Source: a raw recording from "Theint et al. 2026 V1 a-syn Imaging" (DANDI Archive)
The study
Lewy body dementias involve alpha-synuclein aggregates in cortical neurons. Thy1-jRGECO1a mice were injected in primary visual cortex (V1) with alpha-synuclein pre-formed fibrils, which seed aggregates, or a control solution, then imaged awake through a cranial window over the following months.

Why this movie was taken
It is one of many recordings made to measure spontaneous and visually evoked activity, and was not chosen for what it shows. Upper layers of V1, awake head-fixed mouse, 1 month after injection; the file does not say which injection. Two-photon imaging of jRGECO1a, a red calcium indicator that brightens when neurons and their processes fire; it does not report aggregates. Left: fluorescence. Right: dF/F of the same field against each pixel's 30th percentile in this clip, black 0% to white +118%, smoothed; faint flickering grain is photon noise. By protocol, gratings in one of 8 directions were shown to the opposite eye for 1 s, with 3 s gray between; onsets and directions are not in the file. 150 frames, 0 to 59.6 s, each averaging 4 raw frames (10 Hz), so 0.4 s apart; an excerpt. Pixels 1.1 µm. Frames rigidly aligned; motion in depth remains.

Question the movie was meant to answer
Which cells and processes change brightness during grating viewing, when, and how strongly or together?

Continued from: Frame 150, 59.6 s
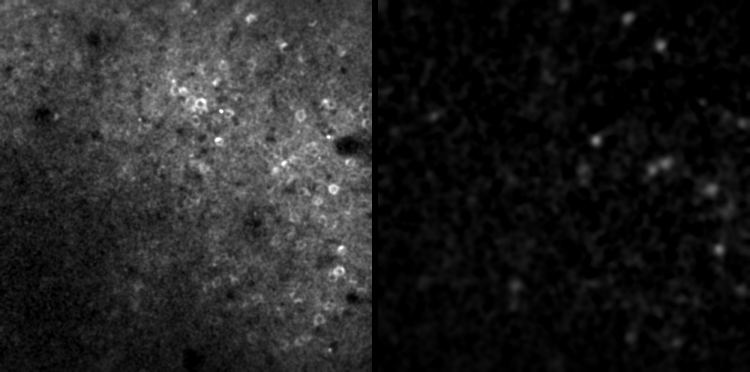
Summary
Excitatory neurons in upper-layer V1 fire in sparse groups on a 4.0 s rhythm, the length of one grating cycle. Fifteen consecutive rounds begin at 0.8 s and every 4 s after, ending with 56.8 s, each lasting about 1.2 s and varying in strength. The rounds at 12.8, 28.8 and 44.8 s are among the weaker. Successive rounds recruit largely different cells, but each later pattern repeats the one 32 s, or eight cycles, earlier: 32.8 s repeats 0.8 s, 36.8 s repeats 4.8 s, and so on for all seven testable pairs. Spikes admit calcium, jRGECO1a brightens, and the signal falls quickly when spiking stops. Between rounds, fewer cells fire, usually for one or two frames. The neuropil rises early in the cycle, by about 5% on average over the later gray period. It also ebbs broadly, as at 7.6, 20.0, 35.2 and 58.4 s, while cell rings stay sharp, so a focus shift does not explain these dips.

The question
Yes, for who fires, when and how together. Somata brighten in time with the grating cycle, and about 60% of large rises start within the 1.2 s response window, twice what chance predicts. Patterns eight cycles apart correlate at 0.55–0.71; no other pairing exceeds 0.41. That is what direction-selective neurons would do if the eight directions were shown in a fixed order. Which direction each pattern belongs to, and the exact onset, are not recorded. Strength is only bounded: the strongest cells exceed +118% dF/F and are clipped. Processes are poorly resolved, with probable dendrites at 4.8 and 29.2 s. Firing at 31.2, 47.6 and 59.6 s falls in the gray period and is probably spontaneous or gray-related. Nothing here addresses alpha-synuclein effects.

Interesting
1. *Touching neurons are tuned differently but overlap.* Beside the small presumed vessel, one cell leads at 4.8 and 36.8 s and its neighbour at 8.8 and 40.8 s, yet both fire at 16.8 and 48.8 s. I am fairly confident, because each response repeats after eight cycles. Known directions and signal unmixing would measure the two tuning curves.

2. *Some neurons stay bright without large transients.* A ring in the upper cluster is bright at 0, 8.8, 29.2, 48.8 and 59.6 s with little dF/F. High indicator expression is likely; raised resting calcium or poor cell health is possible. Confidence in the cause is low. Lifetime imaging with a suitable calcium sensor, or a co-expressed reference fluorophore, could distinguish these.

3. *Neuropil and somata separate in time.* Neuropil is often highest as a round begins and falls while somata are still strong, as at 53.2 s. Early broad synaptic input followed by selective spiking could explain this, and neuropil responses to gratings are known to be more reliable than those of neighbouring somata in mouse V1 (PMC5519560). Confidence is moderate, because 0.4 s frames blur the order. Faster imaging with stimulus, running and pupil records would test it.

